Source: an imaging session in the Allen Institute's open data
# Strong gratings turn down most inhibitory neurons in one mouse's upper visual cortex

Inhibition in sensory cortex is usually expected to grow with the stimulus, keeping pace with excitation. In this mouse most inhibitory neurons did the opposite. They were highly active during minutes of empty grey screen, and while the animal sat still a high-contrast moving grating lowered the activity of five in six of them. Fewer than one in ten was driven.

The suppression had structure. Fast gratings pushed the cells down quickly and released them at once. Slow gratings acted gradually and held them down after the screen had gone blank. Running lifted most of the same cells, by about as much as the strongest gratings lowered them. These neurons behaved as a tonically active population that running turns up and visual contrast turns down.

## The cells and the experiment

Cortical inhibitory neurons fall into a few families. Parvalbumin (PV) cells inhibit the cell bodies of excitatory neurons, and somatostatin (SST) cells inhibit their dendrites. VIP cells mainly inhibit other inhibitory cells, especially SST cells, which inhibit them in return. Neurogliaform cells, common in layer 1, produce slow, diffuse inhibition. Here the calcium indicator jGCaMP8s was targeted to all of these families. The recording does not tell them apart, so every family name given to a recorded cell below is a guess.

The animal was a female, five and a half months old, head-fixed and free to run on a disc. She had no task. A two-photon microscope followed 532 neurons in a 400 µm wide column of primary visual cortex, about 9.5 times a second for an hour. Eight planes, 35 to 305 µm deep, spanned layer 1 to roughly the bottom of layer 2/3.

She saw 1,090 coarse gratings drifting in eight directions, each for two seconds, with one second of grey between them. In one kind of block they drifted at 1 Hz and contrast varied from 5% to 80%. In the other, contrast stayed at 80% and drift rate varied from 1 to 15 Hz. Each block ran twice, with six minutes of grey screen halfway. The logged stimulus times ran 20 seconds ahead of the neurons' responses and are realigned here. Each grating's identity is inferred from its code number, in an order that the responses support.

Activity is given as ΔF/F, the percentage by which fluorescence exceeds a cell's baseline, and differences are given in percentage points. Unless stated otherwise, activity levels come from times when the mouse was still, and from the last second of a grating.

## Contrast suppresses five cells in six

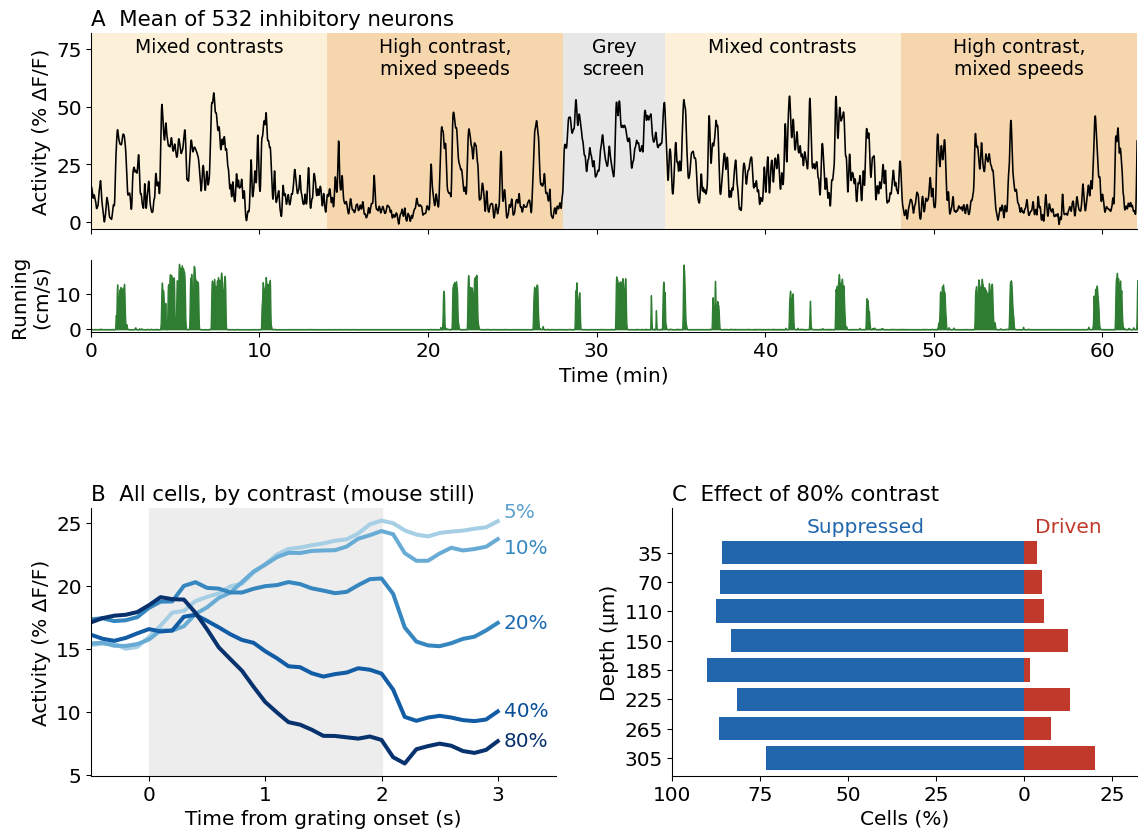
The population averaged 31% ΔF/F during the long grey period (panel A). That level may depend on state or on earlier stimulation, since the 20 seconds before the first grating gave only 9%. It averaged 23% during faint gratings of 5–10% contrast, about the same as on occasional blank trials. Activity fell to 20%, 13% and 9% as contrast rose to 20%, 40% and 80%, and to about 2% during the fastest gratings. The upward drift during faint gratings (panel B) also occurred on blank trials, so it is mostly recovery from earlier stimuli.

Compared with faint gratings, an 80% grating significantly suppressed 446 cells (84%) and drove 49 (9%). The suppressed share was 79% against the grey just before each grating, 69% against the 26 blank trials, and 48% against only the 13 blanks in the same blocks. The typical suppressed cell reached half of its full drop at 29% contrast. Suppression dominated at every depth, involving 73–90% of the cells in each plane (panel C). Nor were these simply tuned cells being shown the wrong direction: 61% of all cells were suppressed by strong gratings even in their best direction.

The effect repeated in both halves of the session, in 80% and 82% of cells. The surrounding mesh of inhibitory axons and dendrites, the neuropil, dimmed too, but its stray light does not account for the result. The suppressed share was 91% with no neuropil correction and 72% with the neuropil signal subtracted in full. Among the brightest quarter of cells, where contamination matters least, it was 92%.

Other work makes part of this familiar. VIP cells are suppressed by large, high-contrast gratings (Millman and colleagues, eLife, 2020). But VIP cells are a minority and cannot supply 84% of a mixed sample unless the sample is badly skewed. A survey of molecularly identified interneurons at similar depths found only one small family, Sncg cells, uniformly suppressed by gratings. The others were predominantly excited, and responsive PV and SST cells almost exclusively so (Bugeon and colleagues, Nature, 2022). That study used finer gratings, at most 60° wide and lasting half a second. Duration may explain some of the difference. In the first half second of a slow, strong grating here, the calcium signal showed suppression in only 27% of cells, and 14% were driven.

A plausible mechanism is that a large, sustained pattern lowers the local excitation on which most interneurons depend. In a cortex stabilised by feedback inhibition, surround suppression reduces excitation and inhibition together, as shown in cat visual cortex (Ozeki and colleagues, Neuron, 2009). Excitatory cells were not recorded here, so this remains a hypothesis.

## Slow gratings leave a trace that fast gratings do not

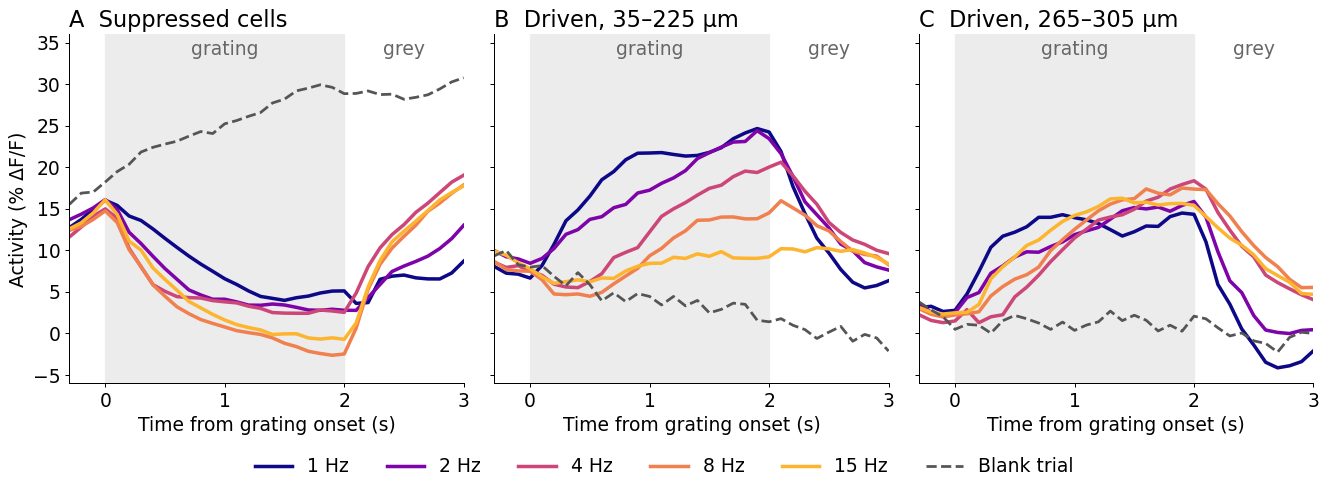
Drift rate changed the timing of suppression (panel A). At 1 Hz the suppressed cells took 0.61 seconds to fall halfway. At 4 Hz they took 0.27 seconds, and at 8–15 Hz about 0.4 seconds to get halfway to a deeper floor. These times include the decay of the calcium signal, so firing probably fell faster.

When the grating vanished, the order reversed. Within a second of an 8 or 15 Hz grating the cells had recovered 16–17 points. They recovered 14 points after 4 Hz, 7 after 2 Hz and only 2 after 1 Hz. The stimulus that suppressed them least while it was present therefore left them least active afterwards, at 7% ΔF/F against 15% after fast gratings.

This held cell by cell. In the grey gap, 73% of suppressed cells were significantly less active after a slow grating than after a fast one, and 1% showed the reverse. The difference appeared in both halves of the session and, more weakly, during running. A sluggish indicator cannot produce it, because the same cells rose promptly after fast gratings.

Two processes seem to be at work. One follows the stimulus closely and dominates at high drift rates. The other builds during slow gratings and outlasts them by at least a second. At 20–40% contrast, population activity actually dropped further when a slow grating ended, as if the grating had been supplying excitation that partly hid the slow process.

That process might be adaptation of excitatory inputs, or slow inhibition through GABA-B receptors, which neurogliaform cells are known to engage. It might also begin in the retina, since a slowly moving pattern should leave a stronger afterimage than a fast one. Whatever its source, the grey second between stimuli was no neutral baseline. Inhibitory activity in that second reflected the speed of what had just been seen.

## The driven minority is tuned, and does not mirror the suppression

The 49 driven cells were close to baseline on the grey screen, at 3% ΔF/F against 35% for the suppressed cells. They made up 20% of the deepest plane and 7% of the planes above it. Many were dim, so both their number and their excess at depth depend on the neuropil correction. Without it, 31 rose significantly to their preferred direction, but only 15 on average over all directions.

They carried far more information about direction, cell for cell. The 49 together identified which of eight directions a slow, strong grating had taken on about 83% of held-out trials, where chance is 12.5%. The same number of suppressed cells managed 35%.

Driven cells differed with depth (panels B and C above). The 26 at 225 µm or shallower preferred slow motion. Measured against blank trials, their response fell from 19 points at 1 Hz to 6 at 15 Hz. The 23 deeper cells responded across the range, by about 11 points at 1 Hz and 13 at 15 Hz. They also rose sooner to slow gratings, reaching half their peak in 0.30 seconds against 0.45. A reasonable guess is that the upper group includes SST cells, recruited gradually by local excitation, and the lower group includes PV cells closer to the thalamic input.

It is tempting to conclude that this minority inhibits the majority. Its contrast sensitivity fits, since it reached half of its response at 20% contrast, a little before the majority gave way. Two observations go against that as a full explanation. The upper driven cells responded least to the fastest gratings, which suppressed the majority most. And within a second of a slow grating, while suppression lingered, the driven cells had fallen back to their starting level or below it.

The deep driven cells, or cells below the imaged volume, could still supply the fast suppression. The lingering part looks more like a loss of drive shared by both groups.

## Faint motion in one direction recruits a small set of cells

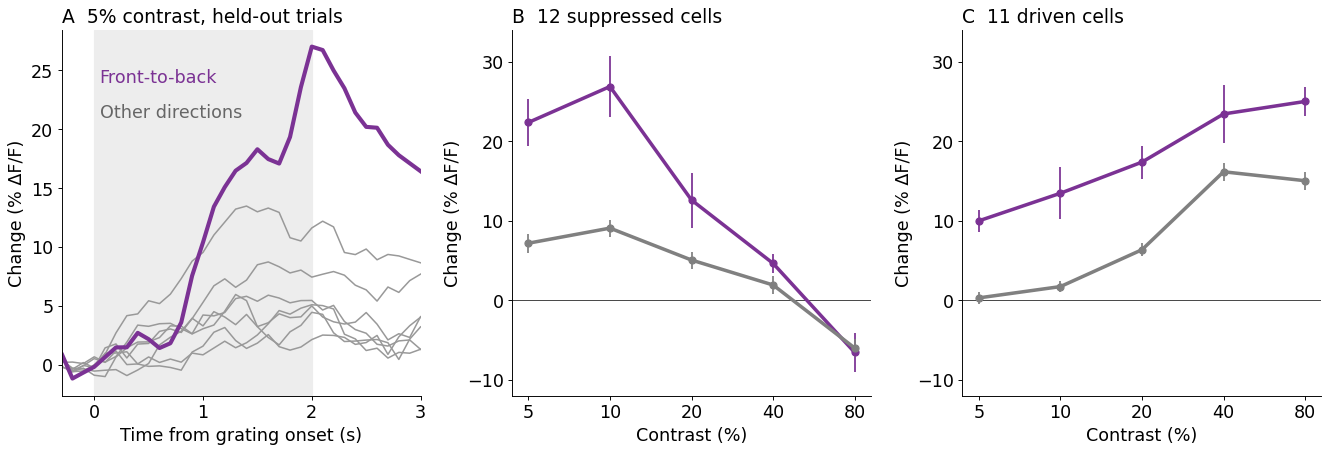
Faint gratings barely moved the population average, yet the cells registered them. Their joint activity identified the direction of a 5–10% grating on 59% of held-out trials, and the neuropil around them did about as well.

One direction stood out. It strongly and selectively excited about 28 cells, against at most 11 for any other direction. Shuffled directions very rarely yielded more than 5. By the usual convention for these stimuli, the favoured direction is front-to-back motion, the way the world slides past an animal moving forward.

The preference carried over to independent trials. A set of 34 cells picked for this preference at 10% contrast rose by 13 points to the same direction at 5% contrast, against 4 points for the other directions (panel A). At this contrast the selective response came late, starting about 0.9 seconds into the grating. That could reflect slow amplification of a weak input within cortex, the time for a stripe to reach a sensitive part of the visual field, or an unmeasured eye movement.

The 28 cells parted ways as contrast rose. Twelve belonged to the suppressed majority (panel B). On the trials that picked them out, they gained 27 points from front-to-back motion at 10% contrast, against 9 from other directions. They lost 7 points to the same motion at 80%. This closely matches the VIP cells described by Millman and colleagues, who proposed that such cells amplify weak signals by releasing excitatory neurons from inhibition.

Eleven others belonged to the driven minority (panel C). At 5% contrast they responded almost only to front-to-back motion, and at high contrast most responded to many directions. This would be unexpected of SST cells, which in that study responded only at high contrast. The faint-motion signal evidently reaches cells with opposite contrast preferences. They may share input from excitatory cells in layer 2/3, which showed a slight bias for the same direction at low contrast in that study.

## Running adds what contrast takes away

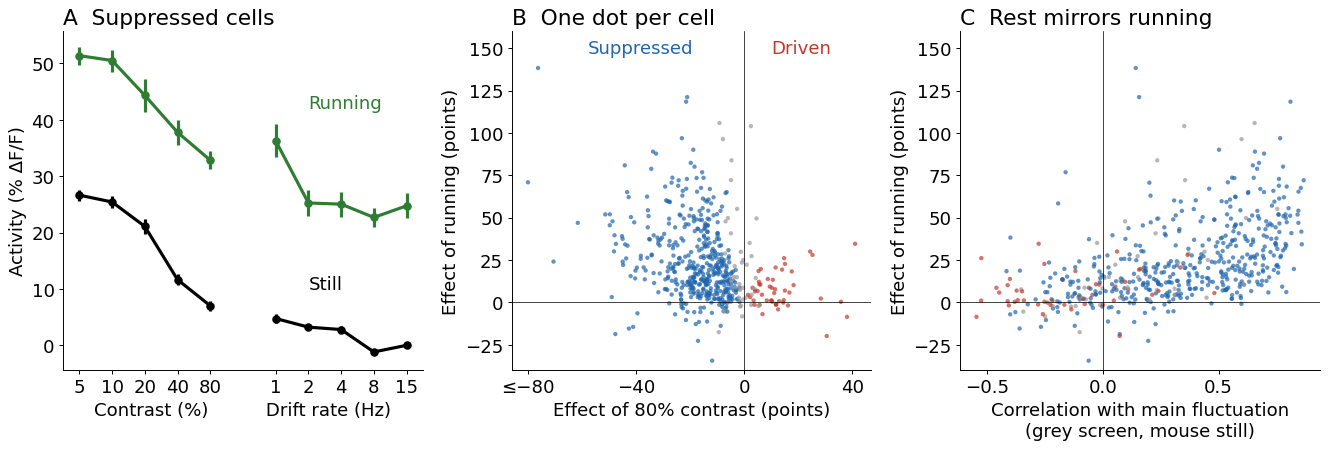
The mouse ran for 16% of the session, typically at 12 cm/s. During the grating blocks, running significantly raised activity in 80% of cells and lowered it in about 5%.

In the average of the suppressed population, running and contrast combined almost by simple addition (panel A). Running added about 25 points during faint, strong and fast gratings alike, ranging from 22 to 32 across the ten conditions. An 80% grating removed 19 points when the mouse was still and 17 when she ran. As a result, these cells were about as active in a running mouse watching the fastest gratings as in a still mouse watching almost nothing. Suppression was less widespread during running, however. Strong gratings then suppressed 51% of cells and drove 16%, against 73% and 7% in an equally small set of still trials.

The two influences were only loosely linked across cells (panel B). Each was a stable trait, with rank correlations of about 0.8 between halves of the session. Cells that gained more from running tended to lose more to contrast (rank correlation 0.36), though largely because some cells had bigger signals overall. Among suppressed cells, the quarter that gained most from running lost 25 points, but the quarter that gained almost nothing still lost 15. A drop in alertness during strong gratings is therefore unlikely to be the whole explanation, and the two influences may arrive by partly separate pathways. Acetylcholine, known to excite VIP and layer 1 cells, is a candidate for the running signal.

The average hides an exception. On the grey screen, 104 cells (20%) lost activity in both long running bouts. They were twice as common below 200 µm as above it, at 28% against 14%, although without neuropil correction only about 40 remained and the depth difference vanished. During slow, strong gratings, 86% of the 104 were more active with running. Two bouts are thin evidence, but a similar reversal is known for PV cells at these depths. Running often lowers their activity on a grey screen yet increases their visual responses (Dipoppa and colleagues, Neuron, 2018). Running may bring such cells both extra inhibition and amplified visual excitation, with the second winning only when the stimulus is strong.

## At rest, the cells fluctuate in the pattern of running

With the screen grey and the mouse still, the cells waxed and waned together. One shared fluctuation accounted for 20% of their variance, against 6% when their timing was shuffled. The cells that followed it most closely were those that gained most from running at other times (rank correlation about 0.6; panel C above). Its relation to suppression by gratings was weaker (0.29). The fluctuation also tracked tiny movements of the disc (correlation 0.50), so it probably reflects changes in arousal that fall short of locomotion.

Seventy percent of suppressed cells clearly rose with the fluctuation, whereas only 10% of driven cells did and 45% moved against it. That opposition is uncertain, because in these dim cells it appears only once the neuropil is subtracted.

Partnerships between cells persisted when the gratings returned. Pairs that fluctuated together on grey also varied together across repeats of a grating, and the two sets of pairwise correlations matched at 0.53. Distance mattered only modestly. The mean correlation on grey fell from 0.14 for cells less than 50 µm apart sideways to 0.09 for cells more than 300 µm apart. Cells that act together are thus intermingled across the column, as expected if they share sensitivity to a widely broadcast signal.

## What this session can and cannot say

In this column, most inhibitory activity was present without any patterned stimulus. Running raised it and strong patterns lowered it, while a small, tuned set of cells became active. A strong stimulus therefore changed which cells supplied inhibition.

That does not mean excitatory neurons received less inhibition overall. Many suppressed cells may target other interneurons, and a few driven PV or SST cells could outweigh them. Calcium imaging also reports fast-spiking cells poorly, and tonically active cells are easier to find, so 84% describes the visible population. The pupil and eyelids could not be checked. Whether such widespread suppression is typical of this stimulus or particular to this mouse and this patch of cortex needs other animals. Molecular identification of these same neurons would test the main prediction, that the suppressed majority extends well beyond VIP cells.

